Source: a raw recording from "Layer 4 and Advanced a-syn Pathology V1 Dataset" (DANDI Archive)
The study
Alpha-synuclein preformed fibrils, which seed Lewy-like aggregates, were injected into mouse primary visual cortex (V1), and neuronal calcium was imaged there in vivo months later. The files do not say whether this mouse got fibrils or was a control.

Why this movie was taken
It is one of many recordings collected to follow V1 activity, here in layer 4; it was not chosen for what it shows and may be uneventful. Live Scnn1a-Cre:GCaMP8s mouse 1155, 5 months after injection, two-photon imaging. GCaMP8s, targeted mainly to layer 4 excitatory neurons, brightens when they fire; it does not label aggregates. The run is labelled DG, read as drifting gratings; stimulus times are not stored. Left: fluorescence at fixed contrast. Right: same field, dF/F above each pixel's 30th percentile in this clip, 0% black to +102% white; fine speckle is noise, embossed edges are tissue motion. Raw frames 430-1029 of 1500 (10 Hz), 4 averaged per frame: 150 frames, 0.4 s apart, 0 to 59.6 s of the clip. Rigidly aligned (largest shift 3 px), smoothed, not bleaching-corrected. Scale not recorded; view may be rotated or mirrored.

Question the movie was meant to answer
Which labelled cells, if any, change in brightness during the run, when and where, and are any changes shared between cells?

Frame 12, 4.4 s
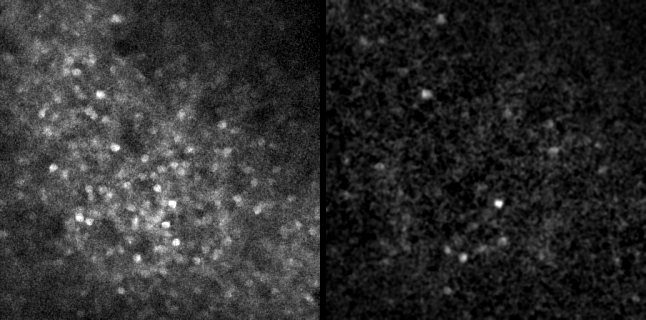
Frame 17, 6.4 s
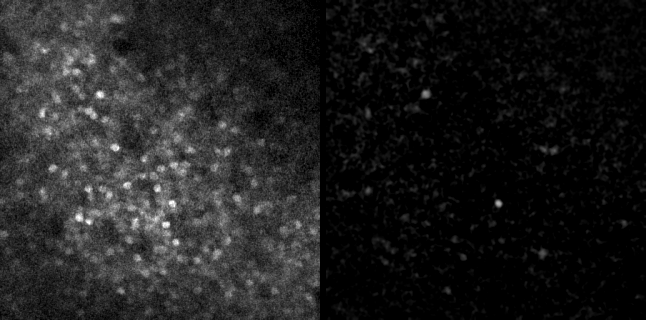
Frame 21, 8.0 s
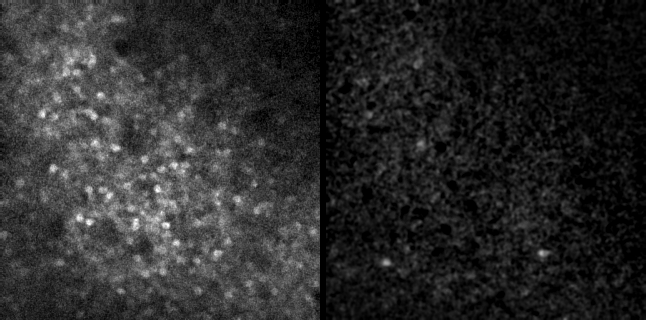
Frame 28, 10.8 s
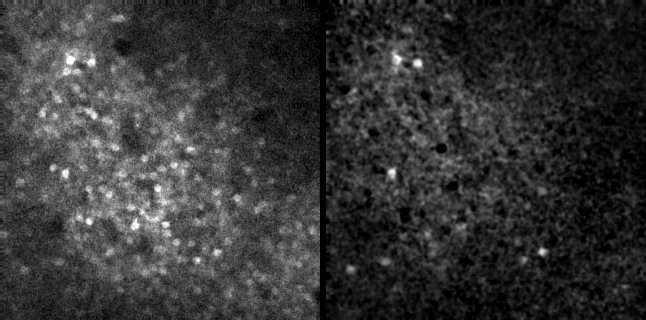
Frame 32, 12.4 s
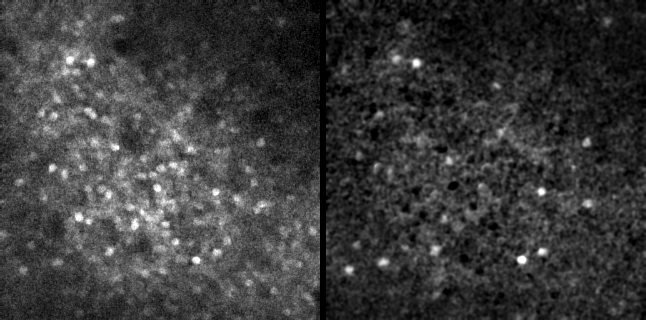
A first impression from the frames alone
The clearest dark 'holes' are future leaders: two of the most active neurons in an off phase. Seen: the sharpest cell-sized dark spot at 8.4-13.2 s sits where the between-cluster neuron is strong at 20.4 s and again at 25.2, 30.4 and 40.8 s. A second spot, visible at times from 4.4 to 13.2 s, coincides with the mid-field soma that dominates at 35.6-37.2 s. The between-cluster cell is also bright in raw fluorescence at 0.8 and 4.8 s, dims around 8-12 s and is bright again by 16.8 s, so its off phase lasts several seconds. Inference: its 30th-percentile baseline is probably set by partly active frames, so dF/F hides tonic activity and shows its pause as a hole. Some neurons may therefore signal by pausing, through inhibition or a non-preferred grating. The notes left the holes unassigned. The surrounding haze rises at the same time, which deepens the contrast.

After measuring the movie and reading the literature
Two busy neurons went quiet for eight seconds
Two brain cells that are among the most active in this one-minute clip really do dim for about 8-10 seconds while the tissue around them brightens, and whether they were actively switched off, or just stopped firing, cannot be told from one episode without stimulus times.

Untested, and said first: whether the pauses follow a grating, a run or a stimulus offset cannot be tested, because no stimulus or running times exist and only a 60 s, four-frame-averaged, contrast-clipped excerpt of the 150 s recording is available. So the mechanism is open.

What is seen: the dark spots are two neurons, 2 of 2, in one episode. At 10.4-13.6 s the hole centres lie within one or two pixels of somata that shine later. One of these somata ranks first of 181 in activity over the clip; the other ranks 15, and first at 35-38 s. Converted back to raw units, A falls from about 157 to 128, then rises to 182; B falls from about 122 to 105 and later reaches 167. Against the first eight seconds A is at 0.91 and B at 0.85 while their nearest neighbours are at about 1.16. The quiet phases last about 9.6 and 8 s. Inactive cells keep their contrast, so focus or motion is an unlikely cause.

Could processing have made it? Averaging to 0.4 s cannot create an 8 s fall. The excerpt matters: the 30th percentile is set by this minute, and black clipping makes the holes look absolute. But the soma-surround lag of A and B ranks first or second of 181 under every baseline from the 5th to the 50th percentile. An earlier test of mine that seemed to blame the baseline was near-circular and is withdrawn.

What counts against the reader's wider reading: only 5 of the 15 most active cells were below their 30th percentile then, and 4 rose by more than 10%; cells below it range from activity rank 1 to 134. In total 25 of 181 cells fell more than 5% in raw, so the pair is not unique. Time-shuffled traces also give holes enriched in active cells, though less than observed. A's raw low level is ordinary (rank 90). B's is not: 19% below its next separate trough, rank 2 of 181, matched by 4 of 924 cells elsewhere. Yet B sat near its 30th percentile beforehand, so a pause in tonic firing is not clearly shown. At three later neuropil peaks both cells were bright, and the tendency of active cells to be dim in this event is absent in five of five other movies.

Nearest paper opened is PMC5955878: seconds-long single-cell drops in V1, but with falling neuropil. Left as new is one uncontrolled instance. The record reports nothing on this. No link to synuclein can be made.

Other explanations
1. Active suppression (inhibition, non-preferred grating). FOR: B's lowest window is 19% below its next (2 of 181); A and B correlate 0.55. AGAINST: one episode; at 3 of 3 later neuropil peaks checked (frames 61, 74, 94) both cells are above baseline; B at frames 1-20 is at 0.98 of its own 30th percentile and 169 of 181 in the dF/F panel, so prior tonic firing is not clearly shown; the lowest windows are not concentrated here. About 20% for B, less for A. It is one possible cause of the low phase, so not exclusive.
2. Only neuropil rises, somata flat (the reader's refuter). Rejected for 2 of 2.
3. Focus shift or motion. Template r lowest in the hole (0.831), and 25 cells fall >5%, which a small axial shift could contribute to; but inactive cells and static contrast are unchanged. About 5-8%.
4. Bleaching or clipping. Rejected: both recover. Removing the slow neuropil trend leaves B rank 2 and raises A to rank 6.
5. Group suppression of active cells. Correlation -0.21 against null 0.11 [-0.04, 0.27] here, positive in 5 of 5 others; 4 cells fell >5% below p30, within the null range 0-4. Not supported beyond this event.
6. Pathology. Not testable: injection unknown.

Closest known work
NEAREST, opened: PMC5955878 (stargazer V1; passages): single V1 neurons in all layers lower their GCaMP6 activity in an 'ictal-low' state. Same: seconds-long drops in V1 cells. Differs: neuropil falls there, with EEG; here neuropil rises, no EEG. Left as new: only a single uncontrolled instance of dim somata in a brighter surround.
PMC5823956 (FISSA; passages opened): subtraction gives negative transients when neuropil exceeds soma signal. Applies to A's below-floor value; the raw fall remains.
PMC5030095 (layers 2/3 and 4; passages opened): diverse locomotion modulation of excitatory cells; possible cause, running not recorded.
PMC6971207 (Scnn1a layer 4; passages opened): responses near zero to familiar gratings; stimulus-averaged over days.
PMC7092962 (layers 2 to 4; passages opened): layer 4 tuned grating responses; supports tuning as a cause of on/off phases.
PMC8643497 (alpha-synuclein cortex; passages opened): 8th-percentile detrending and neuropil correction; no pause result in passages read.
PMC5289925 (abstract only): surround suppression and locomotion modulation of V1 excitatory cells tracked over days.

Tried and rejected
Flat somata with only neuropil rising: rejected. Motion, defocus, bleaching, clipping: little support. Group suppression of active cells: not repeated, 0 of 5. Suppression at every neuropil peak: rejected. A special step at frame 39: 12 cells up, 14 down, within the ordinary range (95th percentiles 38 and 59). Same cells in other sessions: fields do not register. My own errors: first activity ranks (84 and 49) were distorted by clipping; 'B is rank 1 of 181 below its floor' used one fixed window and a white-noise error, and the fairer window-free test gives rank 2, with A rank 90 in raw; 'holes vanish with a 5th-percentile baseline' was near-circular and is withdrawn as evidence that the display makes the holes.

